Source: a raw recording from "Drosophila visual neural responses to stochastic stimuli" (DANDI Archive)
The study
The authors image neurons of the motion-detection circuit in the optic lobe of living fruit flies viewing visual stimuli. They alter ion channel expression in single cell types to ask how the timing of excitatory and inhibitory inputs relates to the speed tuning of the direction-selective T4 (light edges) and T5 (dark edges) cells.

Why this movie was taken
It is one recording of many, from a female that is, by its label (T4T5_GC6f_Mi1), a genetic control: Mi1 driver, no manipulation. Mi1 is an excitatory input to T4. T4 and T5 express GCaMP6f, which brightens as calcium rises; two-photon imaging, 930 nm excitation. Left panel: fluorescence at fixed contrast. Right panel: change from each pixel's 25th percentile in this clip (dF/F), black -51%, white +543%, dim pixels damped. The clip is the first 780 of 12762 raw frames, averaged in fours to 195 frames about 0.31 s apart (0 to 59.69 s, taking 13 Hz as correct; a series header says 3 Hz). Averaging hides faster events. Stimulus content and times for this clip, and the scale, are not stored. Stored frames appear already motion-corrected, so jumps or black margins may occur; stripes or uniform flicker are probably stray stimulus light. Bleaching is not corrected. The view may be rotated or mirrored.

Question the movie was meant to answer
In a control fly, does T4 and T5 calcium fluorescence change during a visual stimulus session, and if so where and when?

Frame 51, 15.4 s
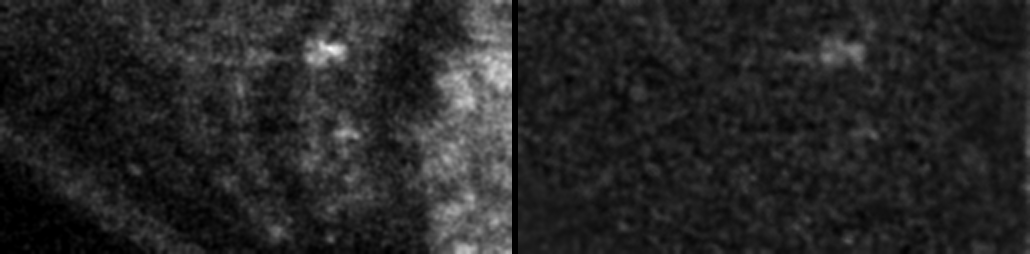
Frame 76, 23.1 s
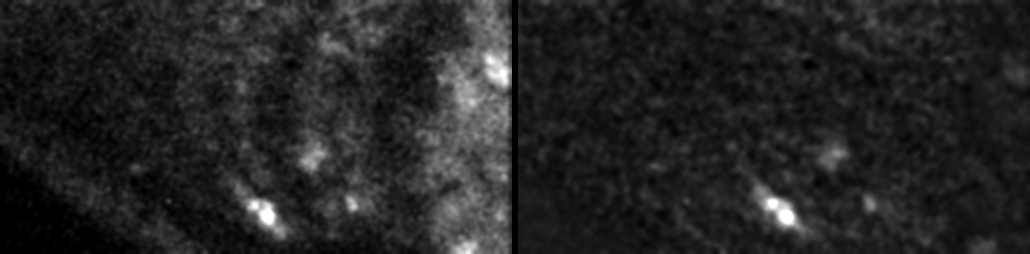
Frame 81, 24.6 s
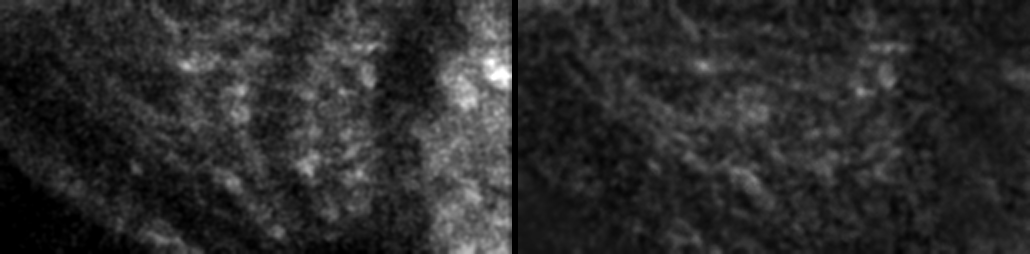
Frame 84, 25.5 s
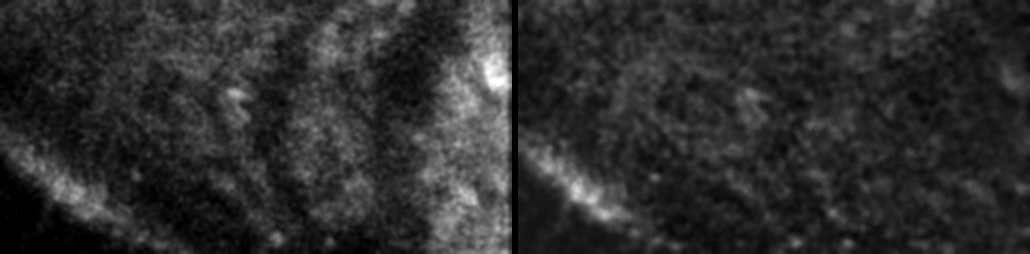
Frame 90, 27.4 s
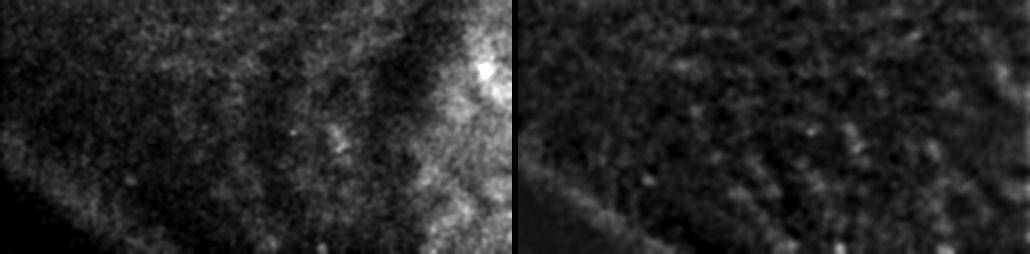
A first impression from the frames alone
A terminal group that fires, holds calcium through the bright interval, then fires again as the glow falls. Frames: near 34.5 s the site gives a strong transient (about 3 dF/F), then stays raised and fluctuating until 45.5 s, and joins a chain that lights at 45.8 s; it is silent by 52.3 s. Earlier it was weakly raised from about 12 s and strengthened at 23.1 s. Its neighbours do not hold. T4 and T5 are usually described as transient motion detectors, so a luminance-linked plateau in one group is unexpected. Inference: tonic depolarisation, flicker response, a local stationary pattern on the screen, or overlap of several terminals.

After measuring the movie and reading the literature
One motion-detector terminal stays active between passing edges
In one control fly, 1 of 105 sampled patches in a layer of motion-detector nerve endings stayed calcium-active through both bright periods of a one-minute clip while the others flashed only briefly; why it does so is untested.

What cannot be tested comes first: the stimulus, eye position and remaining recording are not available, so the cause of this signal is open.

T4 and T5 cells are usually pictured as signalling moving edges and then falling quiet (established knowledge). Most terminals in this control fly do that: activity sweeps the layers at about 8-13, 22-26, 32-36 and 45-49 s and fades. Those are probably slow light and dark edges (inference).

One site in the terminal band stays active between them. It is raised at 11.7-24.9 s with two gaps under 1 s, silent until 34.5 s, then raised without a break until 49.2 s, peaking near 46.8 s. It is the only one of 105 boxes in the band, and of 255 in the neuropil, that holds in both intervals. The first reader's description stands, though the 34.5 s peak is nearer 2 than 3 dF/F.

The signal is far larger than stray light, absent in position-matched quiet frames, and fluctuates more than any other neuropil box. Surrounding texture is almost unchanged during the holds; the whole-field match drops somewhat, so a slight axial shift is not strictly excluded. Four-frame averaging may blend quick transients but cannot make a local rise this long.

The luminance link is loose. Onsets lie near the glow's rise, but the site outlasts its fall by 2.7 s both times and its fluctuations ignore it. In the second interval it starts and ends with waves crossing the site; in the first the waves are disordered and the site peaks before most neighbours, which counts against a simple edge account. I favour a stationary contrast on the lit screen, kept effective by small movements or flicker, at about 40%. Fluctuation gave no consistent link to brain movement. Tonic luminance drive is the main rival, at 27%.

In 0 of 5 other movies does a terminal hold in both intervals; three are fair tests. Two show holds of roughly 5-12 s in one interval, usually the first, and another terminal here holds for 5 s; one site in rec_15982949 is also active at 24.6-28.0 s as the bright phase ends. So long activity between edges occurs occasionally; repetition at one site is so far unique to this fly.

The nearest paper opened, PMC10103069, shows retinal movements exciting HS and VS cells before a stationary grating. What would be new is a long, single-site hold in T4/T5 terminal calcium. The source article could not be opened; no match was found in a limited open search. One site and two intervals make this a modest lead.

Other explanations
1) Tonic luminance (ON) drive of a particular T4/T5 cell or group: 27%. For: 2 of 2 bright intervals, onset near the glow's half-rise (11.7 v 11.7 s; 34.5 v 33.5 s). Against: 104 of 105 band boxes do not do so; strong fluctuation not tracking the glow (r 0.09); unequal levels.
2) Non-static local stimulus content, to which this site is tuned: 15%. For: single sites hold in 2 of 5 other movies, chiefly in the first interval. Against: no ordered spread during the hold; content unknown.
3) Another or ectopic labelled cell with sustained responses: 12%. For: faint streak from the site in the slow-state map. Against: it lies in the terminal layer and joins wave transients.
4) Artefact: 6%. Stray light and lateral shift excluded as main cause; local texture argues against focus change, but the whole-field match does fall in holds, from activity elsewhere or slight axial shift.

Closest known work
Nearest: PMC10103069 (passages read). Flies make small retinal saccades before a stationary scene; retinal movements under 1 degree evoke direction-selective voltage responses in HS and VS cells, weak on a uniform screen. Same: a static contrast can keep the motion pathway active. New here: terminal calcium, a hold of 13-15 s, confined to one site.
PMC8891015 (passages read): Mi9 is active in darkness and silent in light; glutamate in the dark shunts T4. Same: light makes T4 more excitable. Differs: no sustained terminal calcium in those passages.
PMC8371135 (passages read): Tm9 is sustained to full-field OFF and falls to ON; Tm9 and T5 tuning correlate. Differs: sign opposite to a bright-interval hold.
PMC6917495 (passages read): whole-cell T5 responses to static bars and gratings. Differs: voltage; persistent part is hyperpolarising.
PMC8967382 (search opening only, a check, not opened): luminance and contrast in first-order interneurons.

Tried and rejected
Stray light, lateral motion, shot noise and repeated frames were rejected as the main cause. Fast fluctuations could not be assigned; the spectrum peaks weakly near 0.5 Hz in 33 frames. Tracing the whole cell by seed correlation failed: a faint streak, and a soma-like site (434,76) with r 0.34 then 0.06. A strict search found no holders elsewhere; the relaxed one found one-interval holds. Long-run counting fails in rec_15982705 because stray light lifts the field, and dim tissue in the main movie also gives long runs (8.6 s at 184,216), probably stray light on a low baseline.
Processing: four-frame averaging could merge fast repeated transients into an apparent plateau, so continuous elevation is not proven below 0.31 s, but it cannot create a rise lasting 13-15 s at one place. Prior motion correction cannot be undone; the texture test argues against it. The excerpt (780 of 12762 frames) limits repeats to two. The 13 Hz rate is assumed: at 3 Hz every duration would be over four times longer.

